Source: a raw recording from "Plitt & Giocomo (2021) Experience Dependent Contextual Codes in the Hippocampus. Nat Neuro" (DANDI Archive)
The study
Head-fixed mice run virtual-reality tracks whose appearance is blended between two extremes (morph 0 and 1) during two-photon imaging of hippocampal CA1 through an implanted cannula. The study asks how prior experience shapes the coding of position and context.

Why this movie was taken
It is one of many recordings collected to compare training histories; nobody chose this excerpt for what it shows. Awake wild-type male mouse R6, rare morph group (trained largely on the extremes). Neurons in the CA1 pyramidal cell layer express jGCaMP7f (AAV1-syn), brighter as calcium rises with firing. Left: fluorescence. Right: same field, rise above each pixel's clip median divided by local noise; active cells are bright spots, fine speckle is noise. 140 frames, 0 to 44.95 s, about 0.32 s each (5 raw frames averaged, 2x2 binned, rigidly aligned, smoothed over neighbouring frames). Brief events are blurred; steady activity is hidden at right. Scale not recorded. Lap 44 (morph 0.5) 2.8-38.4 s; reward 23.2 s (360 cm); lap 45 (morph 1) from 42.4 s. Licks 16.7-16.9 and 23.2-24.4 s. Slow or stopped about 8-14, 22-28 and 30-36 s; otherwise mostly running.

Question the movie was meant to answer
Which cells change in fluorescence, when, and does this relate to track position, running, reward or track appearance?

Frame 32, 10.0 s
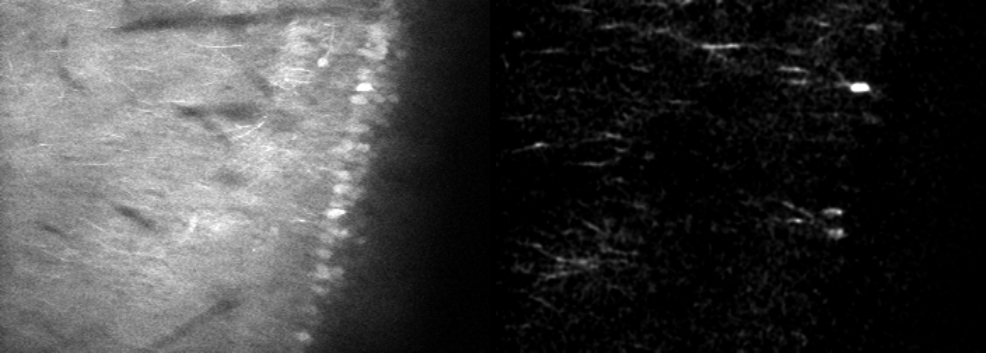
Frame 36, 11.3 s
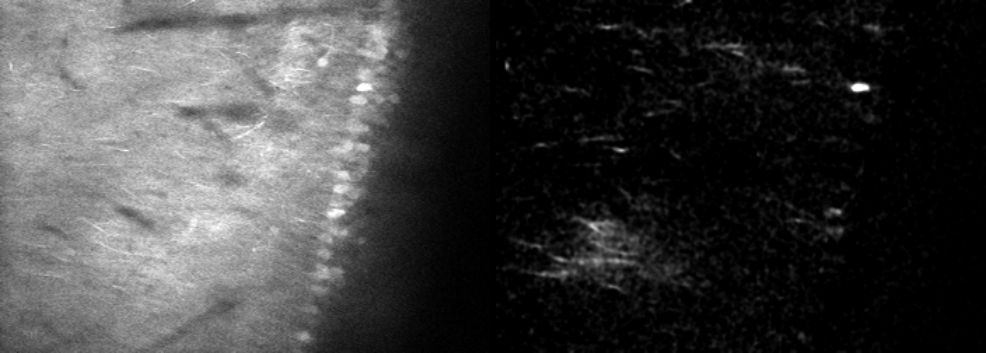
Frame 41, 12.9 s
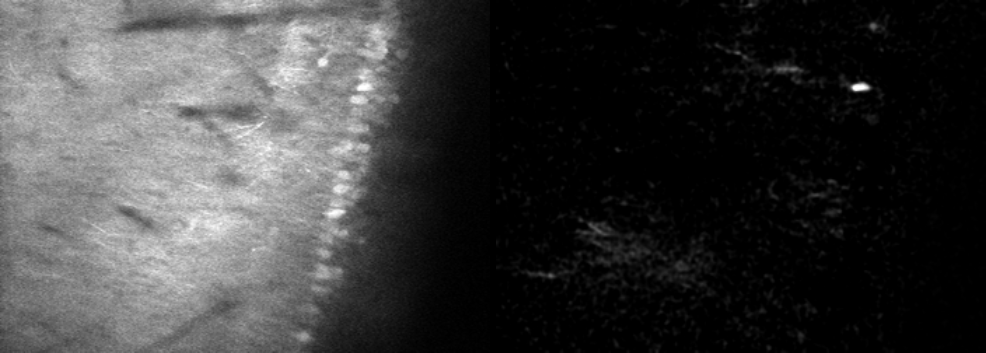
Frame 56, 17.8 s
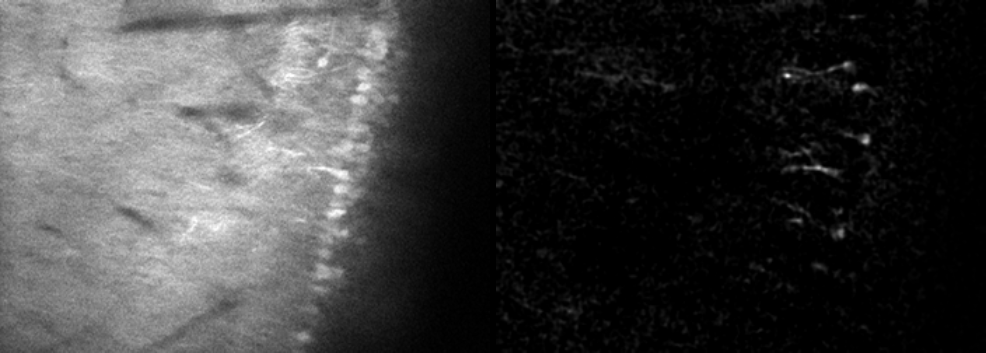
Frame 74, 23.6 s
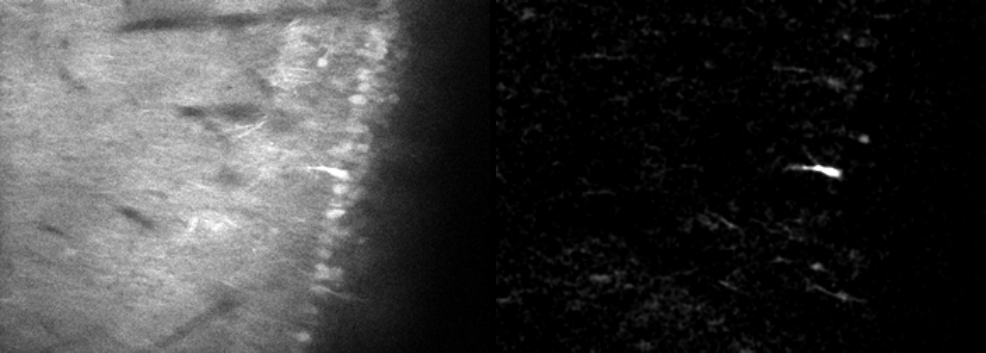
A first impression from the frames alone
Stop-related neuropil signal repeatedly moves from far neuropil toward the pyramidal band over seconds. The notes treat these patches as fixed regions that light and fade, but their centre appears to move inward each time. In the first stop the lower signal begins as far fibres at 10.0 s, is centred nearer the band at 12.6-13.9 s, and its last remnant at 15.2 s is the most band-ward part. Near 28-29 s the far clusters fade while a haze with a tapering process nearer the band peaks later. After 36.5 s the lower patch fades far from the band while a haze closer in survives to about 39 s. The upper-middle haze likewise ends as a tapering tail toward the band. This is far too slow for spike propagation. Possible causes are sequential local dendritic calcium events, input arriving in shifted lamina-like bands, slower clearance in thicker proximal dendrites, or an oblique plane drifting through tilted arbors. The last two are the main dull explanations.

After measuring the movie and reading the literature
Shifting calcium patches in hippocampal dendrite layer
In one mouse's hippocampus, patches of calcium signal among nerve-cell branches glowed for seconds, and in one of four patches the glow clearly reached the side nearest the cell bodies later, but the recording is too short and noisy to show that this inward shift is a rule or what causes it.

Tests against the finding come first. It claims that calcium patches in the dendrite layer move toward the cell bodies at each stop. I compared four patches with simulations in which each keeps one fixed shape and only brightens and fades, with real quiet-period noise added. One of four, the lower patch of the first stop, has a bandward delay beyond that null (p 0.017, uncorrected for four tests); the others give 0.058, 0.067 and 0.317. All four lean bandward, but they were chosen because a reader saw them do so. The tests that would settle it, many stops and an axial reference, cannot be run on this clip.

What is seen: in the first stop the centre shifts about 40 px over 3.3 s, and nearer bins rise, peak and fall later, lagging by up to 1.9 s. It is a far flash followed by a broader second bump, not a smooth slide. In the last stop, an upper patch lights at about 30-32 s and a lower one at about 36 s. A similar haze occurs during running, and the relation to low speed is marginal, so the signal is not purely stop-related.

What is untested is the cause. Overlapping dendritic structures with different time courses, a nearer one late, fit the first stop. Slower calcium handling nearer the band is almost as likely: a low-pass of the far trace explains 87-96% of near-trace variance in the three stop patches, though only 63% in the nearer bin at 28 s. I first took fading filament patterns as proof that new arbours join; the null reproduces that fading, so I withdraw it. Plane drift looks unlikely because in-plane motion and vessel contrast are steady, but small opposite left/right shifts occur and depth was not measured. Temporal averaging and smoothing are symmetric and too short to produce a one-to-two-second lag; right-panel thresholding can exaggerate movement.

The nearest known result I opened is PMC11265795: slow, confined Ca2+ microwaves caused by synapsin-promoter AAV indicators, including jGCaMP7f, in CA1. This mouse has AAV1-syn-jGCaMP7f, and one of its two other movies shows a confined, nearly stationary patch. The link is inference: scale is unknown, patches may be smaller, and no travelling recruitment of cell bodies was shown. None was recognised in three Cre-dependent mice, but those planes are mostly cell bodies.

No other opened movie has comparable dendritic neuropil, and the source paper was unreadable. What remains is one clean late-edge event in one mouse: a lead, not a result.

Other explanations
1) Slower rise and clearance in nearer structures sharing one drive: about 35%. For: low-passing the far trace gives R2 0.96 and 0.89 in stop 1 (tau 1.5, 3 s), 0.89 and 0.92 in stop 3 upper, 0.90 and 0.87 in stop 3 lower, at least as good as a pure delay; onsets in stop 3 lower nearly simultaneous. Against: at 28 s delay beats low-pass in the nearer bin (0.79 against 0.63); stop 1 needs extra time constants of 1.5-3 s. Decay of identified trunks was not measured.
2) Plane drift: about 8%. Against: residual shift at most 0.15 px, steady vessel contrast, structure correlation 0.973-0.994. For: opposite left/right x shifts of about 0.2 px in stop 3, and no z-stack or red label, so axial position is untested.
3) True distal-to-proximal march along arbours or across input laminae: about 7%. Only stop 1 supports it.
4) Chance in a noisy clip: about 5% for stop 1; much likelier for the other three patches, which do not beat the fixed-footprint null at 0.05.
5) Processing: the 5-frame averaging (0.32 s) and the 1-2-1 smoothing are symmetric in time and too short to create a 1-2 s lag. Right-panel thresholding can exaggerate apparent movement, but the timings here use left-panel intensity with local baselines. Excerpting matters: 45 s cannot establish a repeated direction.

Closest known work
PMC11265795 (opened in part; nearest): confined, plateau-like Ca2+ microwaves in CA1 and CA3, 200-300 um across, 5-25 um/s, after synapsin-promoter AAV GCaMP6, jGCaMP7f or R-CaMP; not seen with Cre-dependent principal-cell expression. Same: promoter, indicator family, confined seconds-long events. Differs: recruits neighbouring cells, no dendritic-axis view or stop relation in the passages read; patches here are about 100-160 px at unknown scale. Left as new, if anything: a possible late near-band edge of such a patch in the dendrite layer, in 1 of 4 patches.
PMC6428725 (opened): CA1 oriens/alveus interneuron dendrites, local and spreading transients in immobility; no seconds-long inward shift in the passages read.
PMC9249394 (opened): transverse view of CA1 apical dendrites; spine structure and somatic calcium.
PMC9640570 and PMC10153397 (not opened, abstracts only): PV interneuron dendritic spikes; CA3 dendrite imaging.

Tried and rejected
My first reading, that changing filament patterns show new arbours joining, was withdrawn: a fixed pattern plus noise reproduces it. The claim that directions vary by event was withdrawn for the same reason. Automated 3D event detection was threshold-dependent and merged events; outward low-threshold slopes of -15 and -8 px/s in running went against a bandward rule but were too weak to time in blocks. Not run because the data are absent: timing over many stops in the session, axial tracking, red label. The first script failed on an import.

